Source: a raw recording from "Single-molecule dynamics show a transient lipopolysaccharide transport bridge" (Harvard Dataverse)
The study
The authors follow single dye-labelled subunits of the lipopolysaccharide (LPS) transport machine (LptA, B, C, D or E) by TIRF microscopy in bacteria, inferred to be live Escherichia coli. By general knowledge, these proteins carry LPS from the inner to the outer membrane.

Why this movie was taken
It is one of many recordings for tracking labelled LptA with and without arabinose induction of LptC(G153R), a mutant with disrupted LptA binding. This one is inferred to be an uninduced control because its name lacks the arabinose mark. Yellow to white: labelled LptA, only near the coverslip. Blue: cell bodies from one inverted phase-contrast still taken about 16 s earlier and repeated in every frame, so it cannot show change and may be offset. No stimulus is recorded. 150 frames, 0.10 s apart, 0 to 15.2 s, the start of a 41 s recording; spot-rich 30.7 µm crop, 0.080 µm per pixel. Smoothed, static background subtracted, fixed contrast; brightest objects saturate. No bleach or drift correction. Spots may bleach, blink or leave the lit zone; some may be dye on the glass. Brightness and spot counts are not comparable between movies.

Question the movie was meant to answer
How do labelled LptA spots behave over time in cells where the LptC mutant is not induced?

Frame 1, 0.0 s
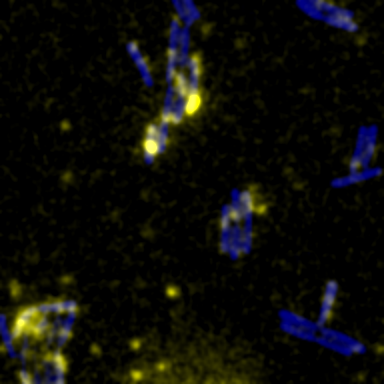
These rod-shaped bacteria, probably E. coli, must keep supplying LPS to their outer membrane, and LptA is the periplasmic link in that route. From other work, the LptB2FG ATPase extracts LPS from the inner membrane and passes it through LptC to LptA, which delivers it to LptD and LptE for insertion into the outer leaflet (PMC7237710). An LptA held in such a bridge is tethered to both membranes and should move slowly. Unbound LptA should roam the periplasm, fast enough to blur over 0.1 s. Here LptC(G153R) is presumably uninduced, so normal LptC should offer LptA its docking site, and the movie asks whether LptA spots stay put, wander or vanish.

The upper chain is a raft of separate rods lying side by side, each with its own periplasm. Its two lowest rods run alongside each other, and a rod on the flank ends in a bright focus. Labelled LptA is very uneven between cells: the upper chain and the lower-left cluster carry patchy signal, often along cell edges, while several other rods show almost none, perhaps from sparse labelling or poor contact with the lit zone. Two saturated foci, one in the lowest rod and the upper one in the flank rod near its lower pole, are probably many dyes together, such as aggregated protein or adsorbed dye, rather than single bridges. Spots away from any cell are probably dye on the glass and offer an immobile comparison. One frame cannot distinguish bridged from free LptA.

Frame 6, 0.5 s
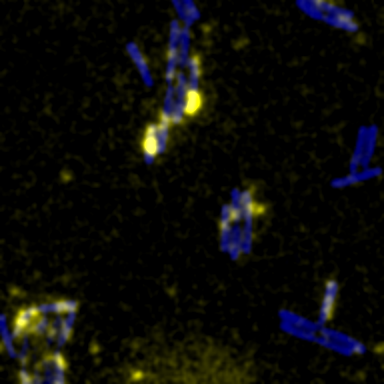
Most of the labelled LptA that can be followed stays where it was over this half second, but some patches are lost. The edge signal in the lower-left cluster and the flank spots of the central group keep their places, as slow or tethered LptA would, though dense labelling could hide exchange between molecules. In the middle of the upper chain a patch thins, mostly within the first 0.1 s, and the small rod beside the chain loses its polar signal by 0.2 s. Those molecules may have bleached, blinked, or diffused around the cell out of the lit zone; no path is visible to decide.

The cell-free spots show how much of this dye loss alone could explain. One bright spot on the glass holds still and steady through 0.4 s, then nearly vanishes in one frame, as expected for a single dye bleaching or blinking. Disappearance within a cell therefore cannot be read as LptA leaving a bridge. Both saturated foci persist, consistent with many dyes.

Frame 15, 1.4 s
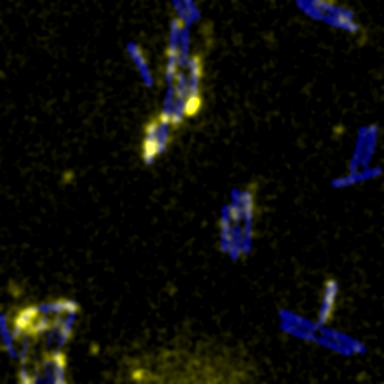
The labelled LptA is losing signal in some places, gradually or in steps, while much of the rest keeps its place and one cell gains. Both saturated foci in the upper chain shrink over this 0.9 s, the lower one mostly by 0.8 s and the upper one at 0.9 s. That fits dyes bleaching a few at a time within a large cluster, though molecules leaving it would look similar, and saturation hides the true loss. The upper focus also shifts slightly along its rod, because one side faded rather than because the whole cluster moved.

Beside the central group, the bright flank spot weakens at 1.0 s, holds near that level for about 0.2 s, then is gone by 1.4 s without a visible path. Stepwise bleaching of a few dyes could explain this, but so could release and rapid diffusion, and the spot may lie on the glass. The lower-left edge signal persists, compatible with slowly moving or tethered LptA. The small upright rod has brightened by about a third since the start, so signal is not only being lost: LptA is entering its lit zone, or dark dyes are recovering. A new faint spot away from cells, near the right-hand pair, is probably dye reaching the glass or recovering from a dark state.

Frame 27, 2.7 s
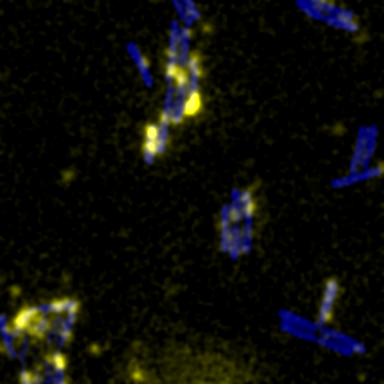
Labelled LptA in the upper chain now regains signal as well as losing it, so its fading was not all permanent bleaching. The lower focus dims by 1.6 s, rebuilds to saturation by 2.2 s and holds through 2.4 s. By 2.7 s it is weaker, and a second bright spot sits about 1 µm up the same rod, where a weaker patch already lay. The upper focus, which had shrunk by 1.4 s, also grows back in place by 2.2 s. That corrects my emphasis on stepwise bleaching here: dyes may be blinking, or mobile LptA may be moving within each cell and in and out of the lit zone. A shift of LptA between the two sites in the lowest rod is possible, as free periplasmic protein could cover that distance in 0.3 s, but no path shows.

LptA signal in the middle of the chain builds from 2.4 s and at 2.7 s suddenly extends about 0.6 µm further. By contrast, most lower-left edge signal keeps its place, as do several spots on the glass, so persistence alone does not prove bridging.

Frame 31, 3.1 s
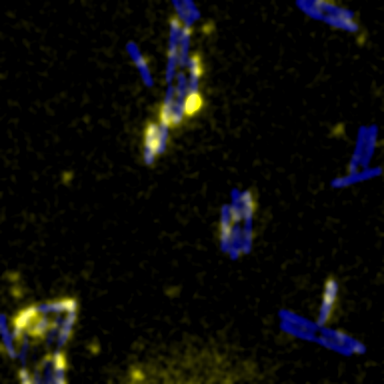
Labelled LptA in the lowest cell of the upper chain keeps redistributing without being used up, which strengthens the case for mobile or blinking molecules over bleaching alone. The lower of its two bright sites dims by 2.8 s and the upper one by 3.0 s, then the lower site is brightest again at 3.1 s. LptA diffusing along the periplasm could do this, but so could independent blinking at two fixed sites, as no spot is seen crossing between them.

The mid-chain patch that flared at 2.7 s fades over about 0.4 s and is gone by 3.1 s, so it was short-lived. Meanwhile, signal grows on the chain's flank and at the junction below. If these are separate cells, their periplasms are not connected and LptA could not have passed between them. In the small upright rod, signal leaves the lower end and concentrates toward the upper. The upper focus and lower-left edge signal largely hold, suggesting a less mobile or denser population.

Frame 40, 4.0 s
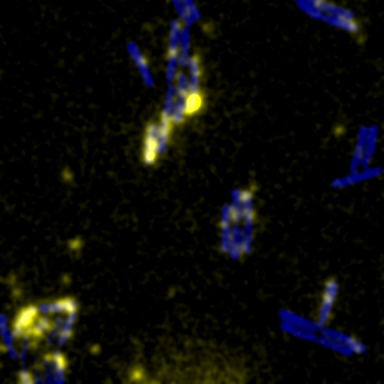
Labelled LptA in the lowest rod of the upper chain seems to alternate between a confined state and a more spread one. Its lower site dims at 3.3 s, saturates at 3.4 s and stays in place through 3.9 s while the upper site fades. By 4.0 s, signal suddenly extends just under 1 µm to the cell's lower pole. LptA released from the held site could diffuse that far in 0.1 s, but the original site stays bright, so other molecules arriving at the pole or recovering from a dark state fit equally well.

In the rod alongside, a patch at the junction at 3.9 s gives way at 4.0 s to signal about 0.9 µm further down the same rod. One frame is enough for free periplasmic protein to move that far, so this suggests mobile LptA, though two dyes switching would look alike.

Labelled LptA on the chain's flank fades mostly after 3.5 s, so the growth noted at 3.1 s was temporary. The central group brightens briefly at its upper right. The upper focus and lower-left edge signal still hold. A new spot on the glass appears by 3.5 s and stays put, showing that a sudden start followed by immobility need not mean docking.

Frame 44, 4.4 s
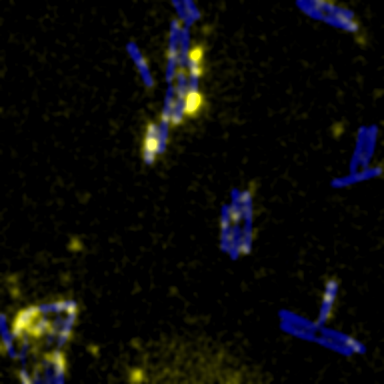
Labelled LptA in the lowest rod of the upper chain returns from a spread pattern to a compact one. The pole signal drops by 4.1 s, returns partly at 4.2 to 4.3 s, and by 4.4 s a compact, saturated spot occupies the old site. Recapture of LptA moving within the cell would fit, but so would dyes blinking at a fixed site. The signal on the adjoining rod also fades, mostly by 4.3 s.

A bright spot abruptly appears on the chain's flank at 4.3 s and stays at 4.4 s, while a weaker one about 1 µm below it brightens. It lies at the upper pole of the rod that carries the saturated upper focus, so the two share a periplasm. Even so, the focus is an unlikely direct source: crossing about 3.6 µm in 0.1 s would outpace typical periplasmic diffusion. Local dye recovery, or LptA arriving from nearby or from outside the lit zone, is more plausible.

The lower-left edge signal now weakens, although its pattern remains, consistent with bleaching of slow LptA. A spot on the glass vanishes between 4.2 and 4.3 s without any cell being involved.

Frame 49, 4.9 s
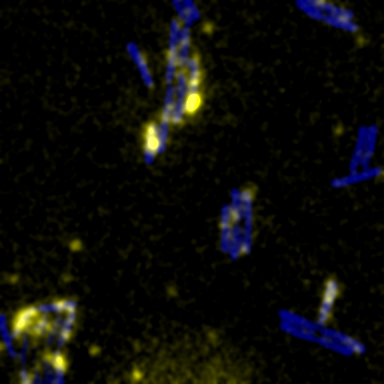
Labelled LptA in the lowest cell of the upper chain now occupies both bright sites at once, which weakens the idea of one fixed pool shuttling between them. The lower site stays bright and in place throughout, while the polar signal beyond it is gone by 4.5 s and the upper site brightens clearly at 4.9 s. Additional LptA arriving from elsewhere in the periplasm, or dyes there recovering, would fit better.

The bright flank spot collapses between 4.4 and 4.5 s, after only about 0.2 s. Weaker signal remains along that flank and by 4.9 s lines the edge down to the upper focus. LptA spreading from the spot is possible, but blinking or bleaching is too, so its brief stay is no measure of bridge lifetime.

In the lower-left cluster, one patch tightens by 4.6 s and holds, as newly confined LptA or a recovered dye would. The small upright rod brightens mainly at 4.9 s, too recently to interpret.

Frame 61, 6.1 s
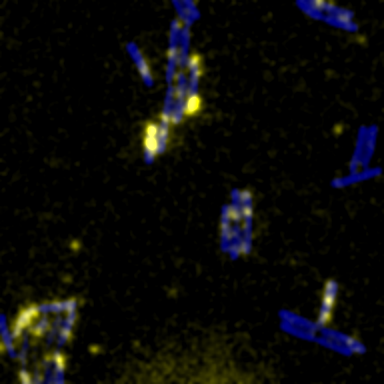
Labelled LptA in the lowest rod of the upper chain fades and recovers at both bright sites together, which fits neither one pool shuttling between them nor independent blinking well. Both are dimmer by 5.1 s, rebuild from 5.5 s and are saturated about 1 µm apart at 6.1 s. The saturated upper focus and the spots on the glass stay bright during the dip, so a field-wide change in illumination is unlikely. The cell rocking slightly in the thin lit zone, or LptA exchanging with a shared periplasmic pool, could explain it.

In the flank rod, LptA signal goes from lining the edge to a compact spot at the upper pole, brightest at 6.0 s and close to the spot seen at 4.3 s. Loss of dyes between could produce this without transport, but a return to that pole hints at a recurrent site. A mid-chain patch appears at 5.4 s and has largely dispersed by 5.7 s, perhaps briefly confined LptA.

In the small upright rod, a focus begins to build near mid-cell from about 5.6 s while signal also rises toward its lower end, so LptA is arriving there or dyes are recovering. The upper focus shrinks by 6.1 s and the lower-left edge patch weakens, both compatible with bleaching in place. A spot on the glass is also lost by 5.9 s.

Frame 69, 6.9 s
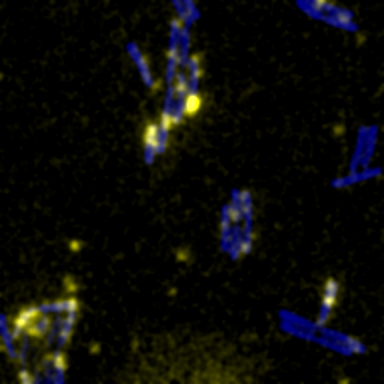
Labelled LptA in the lowest rod of the upper chain goes through another shared dip, and this time the loss outlasts the recovery. Both sites weaken at 6.4 s, the lower one rebuilds by 6.5 s, and by 6.6 s they merge into one elongated patch. That patch has lost its saturated core by 6.9 s. The spots on the glass stay steady, so the cause lies in the cell: exchange with mobile LptA, blinking, bleaching or a slight rocking.

The junction brightens by 6.2 s and remains bright. It lies on the rod alongside, whose periplasm is separate, so LptA lost from the lowest rod is an unlikely source, and its rise also precedes most of that loss.

In the small upright rod, signal again leaves the lower end, mostly by 6.6 s, while LptA brightens into a focus near mid-cell that peaks at about 6.5 s and has dimmed slightly by 6.9 s. Mobile LptA being gathered at mid-cell would fit, though bleaching below and dye recovery above would look similar. A spot that appears on the glass by 6.7 s stays put, without any cell involved.

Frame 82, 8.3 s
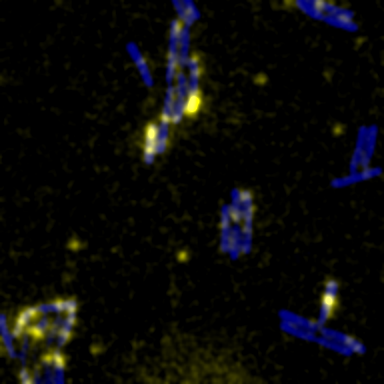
Labelled LptA in the lowest rod of the upper chain regains saturation by 7.1 s, so the loss seen at 6.9 s was reversible. The signal stays merged through 7.5 s, then resolves by 7.9 s into two sites about 1.4 µm apart; by 8.3 s the upper one dominates. LptA repeatedly held in the same regions but exchanging with mobile molecules would fit, as would blinking within a dense fixed population.

In the rod alongside, the junction signal peaks at 7.1 s as a streak, then spreads down that rod and reaches its lower part by 7.5 s as the junction fades. This progressive displacement, over 1 µm in about half a second, is better explained by LptA moving along the periplasm than by dyes switching in place, although several molecules may be involved.

The saturated upper focus broadens through 7.9 s, then shrinks, so its size is not a simple bleaching record.

In the small upright rod, the mid-cell focus weakens to a minimum at 7.2 s, then re-forms abruptly at 7.7 s and holds to 8.3 s as signal nearer the upper end drops. This is probably LptA gathering at a confined site, though dye recovery there plus loss above would look alike. A new spot on the glass at 8.3 s shows how easily dye appears without docking.

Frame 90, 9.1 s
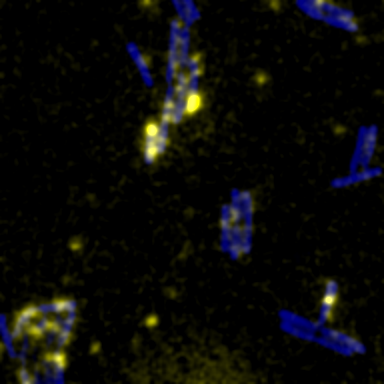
Labelled LptA in the small rod beside the chain now behaves as mobile protein might. A patch appears near its upper end by 8.6 s, lies at the opposite end at 8.8 s, then sits weakly near mid-cell from 9.0 s. The largest step, roughly 2 µm in about 0.1 s, is long for one molecule diffusing in the periplasm, so successive LptA molecules entering the lit zone, or dyes blinking, may explain it better.

In the rod alongside the lowest one, a compact spot switches on at 8.4 s, about 1 µm above the junction, and then holds its place and brightness through 9.1 s. An LptA arriving and being held would do this, as would a dye recovering there.

In the lowest chain rod, LptA stays at two sites, which trade brightness before the upper becomes compact and saturated at 9.1 s. They are now about 1.6 µm apart, so the population within each region is probably changing.

In the small upright rod, the mid-cell focus stays in place and dims slightly near the end, as bleaching of confined LptA would, though partial release is possible. On the glass, the spot seen since 6.7 s disappears by 9.1 s, while the one that appeared at 8.3 s persists and another starts at 8.9 to 9.0 s.

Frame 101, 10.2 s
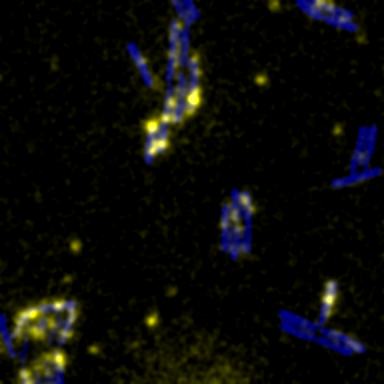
Labelled LptA in the rod alongside the lowest one gives the best sign yet of a molecule being held, moving and being held again. The compact spot that had sat about 1 µm above the junction half-fades at 9.6 s and is gone from 9.7 to 9.9 s. Over just those frames a spot of similar strength stands at the junction, and at 10.0 s it fades there as the first site lights up again. A step of 1.0 to 1.3 µm in about 0.1 s is fast but possible in the periplasm, so one LptA moving out and back is plausible; two dyes switching in opposite senses would be a coincidence, but cannot be excluded.

LptA in the lowest rod varies separately at its two sites. The lower site brightens by 9.3 s and holds at 9.5 s while the upper one dims, then the upper rebuilds by 9.6 s. This makes simple rocking of the cell, which I raised for the shared dips, unlikely as the only cause. From 9.9 s another spot lies about 0.8 µm from the lower site, within the rod alongside. Because the periplasms are separate, it is probably a different LptA and not one that crossed over.

The saturated upper focus loses its lower part between 9.7 and 9.8 s, leaving weaker signal there, as bleaching or release from a dense cluster would. The lower-left edge signal persists, compatible with slow or tethered LptA, but glass-bound spots persist just as long.

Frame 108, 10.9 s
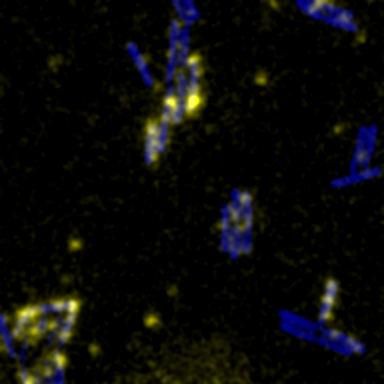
Labelled LptA in the lowest chain rod passes from compact sites to a spread pattern along the cell. Signal moves toward its lower pole by 10.6 to 10.7 s, while the upper site stays saturated. That site then collapses between 10.7 and 10.8 s. The polar signal therefore did not depend on that collapse. Because the cell looks dimmer overall by 10.9 s, synchronous loss of many dyes, or LptA leaving the lit zone, must explain part of it; release into the periplasm could explain the rest.

The rod alongside loses its low spot after about 0.6 s, by 10.6 s. Its compact spot above the junction, steady since 10.0 s, steps up to saturation at 10.8 s without moving, as if a second labelled LptA joined the same place or a dye there recovered. It lies over 2 µm from the collapsing site and in another cell, so transfer is unlikely.

In the flank rod, LptA signal rises at the upper pole and along the edge from 10.6 s and is brightest at that pole at 10.8 s while the focus at the other end persists. This is the same pole that lit up at 4.3 and 6.0 s.

In the small upright rod, the mid-cell focus dims at 10.7 s and signal reappears at the lower end by 10.9 s, compatible with LptA escaping confinement or with blinking. The lower-left edge signal persists.

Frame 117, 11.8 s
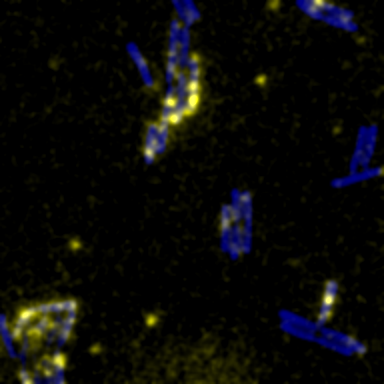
Labelled LptA in the lowest chain rod rebounds from the dip at 10.9 s, so permanent bleaching was not that dip's main cause. Its upper site saturates at 11.0 s and signal lower in the cell brightens by 11.2 s. Both have faded by 11.4 s, and the cell then stays at roughly half its earlier brightness, with weaker, shifting signal that favours the lower pole at 11.8 s. Exchange with mobile periplasmic LptA fits the rebound, as does reversible blinking; the later loss may be bleaching or LptA leaving the lit zone.

As that cell fades, a compact spot brightens at the lower pole of a rod higher in the chain by 11.3 to 11.4 s and persists. Signal briefly spans the boundary between them, making transfer tempting, but these are separate rods, so independent arrival or dye recovery is more likely. LptA signal also runs from this pole to the upper focus in the next rod, following the cell ends, consistent with an envelope location.

In the rod alongside the lowest one, the compact spot above the junction stays saturated and in place throughout. LptA held this steadily is what tethering predicts, but dye on the glass is just as steady.

In the small upright rod, the mid-cell focus re-forms by 11.6 s and saturates at 11.8 s, while the upper end weakens. Return to the same region favours a recurrent confinement site, but fixed blinking dyes remain possible.

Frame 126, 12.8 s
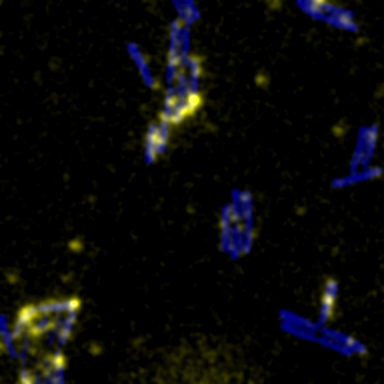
Labelled LptA in the lower-left cluster, whose edge pattern had mostly held, now shows local change within it. A compact spot forms partway along the upper edge at 12.1 s and fades from 12.3 s, just as the adjacent corner first lights up, about 1.4 µm away; the corner then strengthens and saturates at 12.8 s. LptA moving along the envelope and being held at the corner would fit this timing, but no spot crosses the gap. Separate arrivals or dye recovery remain possible.

In the upper chain, the spot above the junction stays saturated until 12.5 s, completing nearly 1.8 s in one place. At 12.6 s it drops in one step to about its level before 10.8 s and does not move. Loss of one of two labelled LptA molecules, by bleaching or by unbinding, would do this. The spot at the lower pole of the rod next to it dims at 12.3 to 12.4 s and is bright again at 12.5 s, when signal also broadens toward the persistent upper focus. These lie in different rods, so LptA is unlikely to have passed between them.

In the small upright rod, the focus dims and recovers in place by 12.4 s, favouring fixed blinking dyes or exchange at one site. A glass spot vanishes by 12.0 s, again without any cell.

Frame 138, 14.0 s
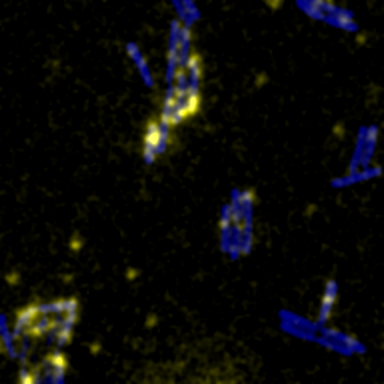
Labelled LptA in the lowest chain rod again passes from spread to compact. Signal fills much of this rod and part of the one alongside at 13.2 s, dims by 13.4 s, then builds at a site nearer mid-cell that is saturated and largest at 14.0 s, while a polar spot about 1.6 µm away, clear at 13.6 and 13.8 s, fades. Mobile LptA being captured would fit, but this site was already brightening before the pole faded, so local dye recovery could contribute. It lies clearly below the upper site that dominated until 11.2 s, so LptA is not simply returning to one fixed place.

The upper focus I treated as persistent shrinks by 13.4 s, then rebuilds by 13.8 s as a streak reaching toward the next rod. This favours a changing, envelope-associated population over one fixed aggregate, though blinking in a dense cluster remains possible. The spot above the junction holds its reduced level in place.

In the lower-left cluster, the corner spot holds through 13.3 s and is lost by 13.6 s. The upright rod's focus drops over much the same time, leaving weaker signal. Release or bleaching could explain either loss; a glass spot also dims then, so neither loss dates LptA unbinding.

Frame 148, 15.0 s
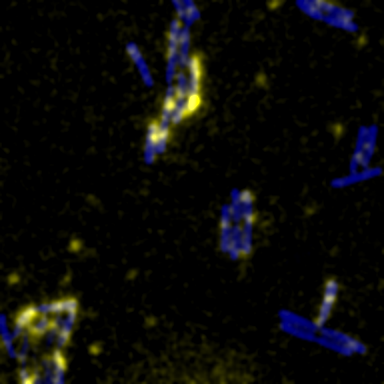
Labelled LptA in the lowest chain rod leaves its compact state again: the saturated site collapses by 14.2 s, and weaker, shifting signal ends at 15.0 s as a patch at much the same level, with a second one beside it in the rod alongside. Exchange at a preferred region fits, as does blinking among dyes held there. The spot above the junction steps back up to saturation at 14.7 s without moving, as at 10.8 s, so this fixed place regains label and does not simply bleach.

The upper focus tightens by 14.3 s and stays in place, while the streak below it flares at 14.6 s and fades at 14.7 s. LptA also gathers at the far pole of the same flank rod from 14.4 to 14.6 s. At 15.0 s signal suddenly lines about 3 µm of that rod, nearly its whole length. LptA spreading through the rod's periplasm would look like this; the focus remains bright, so wholesale release from it is unlikely.

In the upright rod, signal spreads from mid-cell toward the upper end by 14.8 s, compatible with escape from confinement.

Over these 15 s, LptA signal combines recurrent sites with rapid redistribution. That is compatible with tethered and mobile pools, but does not identify bridges or give their lifetimes.

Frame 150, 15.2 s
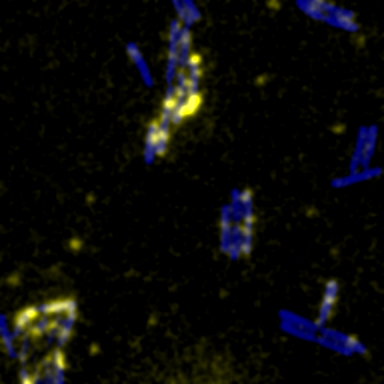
Labelled LptA in the chain's flank rod goes from spread along the cell to concentrated near its two ends, the clearest spread-to-compact change of the movie. The line of about 3 µm at 15.0 s thins by 15.1 s, and at 15.2 s a compact, saturated spot marks the rod's upper pole while the upper focus, near the lower pole, extends toward the next rod. Mobile LptA collecting at both ends would fit, since 1 to 1.5 µm in 0.2 s is plausible in the periplasm. Loss of dyes between the ends plus local recovery would look the same. The same pole lit up at 4.3, 6.0, 10.8 and 14.6 s, so it is probably a recurrent site.

In the lowest chain rod, the patch persists and the pole stays dark. The signal that extends downward beside it lies in the neighbouring rod, toward that rod's own pole, so it does not show LptA escaping from the patch. The spot above the junction stays in place. The lower-left edge signal keeps its overall pattern. Holding at these sites still cannot be equated with docking on LptC.

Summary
LPS made at the inner membrane must cross the periplasm. From other work, LptB2FG extracts it and passes it through LptC to LptA, which bridges to LptD/E in the outer membrane (PMC7237710). Bridged LptA should move slowly, while free LptA should cover about a micrometre within a few tenths of a second.

In this movie, LptA signal combined persistent regions with rapid rearrangement. The upper chain is a raft of separate rods. Its lowest rod switched repeatedly between compact and spread patterns (4.0 to 4.4, 10.6 to 11.0 and 13.2 to 14.2 s) and was left dimmer after 11.4 s. In the rod alongside, a compact spot appeared at 8.4 s, was replaced by one about 1 µm away at 9.7 to 9.9 s, returned at 10.0 s, then stayed fixed to 15.2 s while stepping between two brightness levels. In the flank rod, the upper focus stayed in one region but changed in size and shape, and the opposite pole lit up five times. The upright rod formed a mid-cell focus by 6.5 s, re-formed it at 7.7 s, and lost most of it by 13.6 s. The lower-left cluster largely kept its edge pattern. Bleaching alone cannot explain the recoveries. Exchange with mobile LptA and reversible blinking both can, but eight dye spots followed on the glass showed no brief dark gap in about 60 spot-seconds, so fast blinking is the weaker explanation, unless dyes behave differently in cells.

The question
The movie answers partly. With the LptC mutant presumably uninduced, some LptA signal stays in place for seconds (the upper focus and lower-left edge, 0.0 to 15.2 s; the fixed spot, 10.0 to 15.2 s), while some appears, vanishes or redistributes within 0.1 to 0.3 s (4.0, 4.3 to 4.5, 10.8, 15.0 to 15.2 s). Signal also spread down one rod over about half a second (7.1 to 7.5 s). Tethered and mobile pools would produce this mixture. The exchange at 9.6 to 10.0 s is the best candidate for a single LptA leaving a site and being held again, but its path was not seen, and the brightest regions are too dense for single-molecule reading. Some glass spots last from 0.0 or 3.5 s to the end, while another vanishes within half a second, so spot duration is not bridge lifetime. An effect of the mutant needs trajectory statistics from several recordings: one same-day induced movie also shows bright cells with lasting signal beside dim rods, so a look alone does not separate the conditions.

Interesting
First, LptA signal returns to the same places, notably the flank rod's upper pole (4.3, 6.0, 10.8, 14.6 and 15.2 s) and mid-cell in the upright rod. These could be envelope zones rich in Lpt machines, or fixed clusters of dye. I am fairly sure of the recurrence and unsure of the cause. Sparse labelling with a second tag on LptD or LptC, plus fixed cells as a blinking control, would test it.

Second, the fixed spot above the junction gains and loses brightness in steps without moving (up at 10.8, down at 12.6, up at 14.7 s). One or two LptA molecules joining and leaving one place would do this, as would a dye recovering there. Confidence in the steps is good, in the cause low. Photon-counted traces without saturation would show whether each step equals one dye.

Third, labelling differs strongly between cells: the rods beneath the upright rod stay mostly dark, while the chain and lower-left cluster stay bright. Two other recordings also have bright clusters beside dimmer rods. Bright cells might have more LptA, or leakier outer membranes that admit more dye. The difference is clear, but its cause is not, and contact with the lit zone could matter. A permeability stain and whole-cell fluorescence would help.

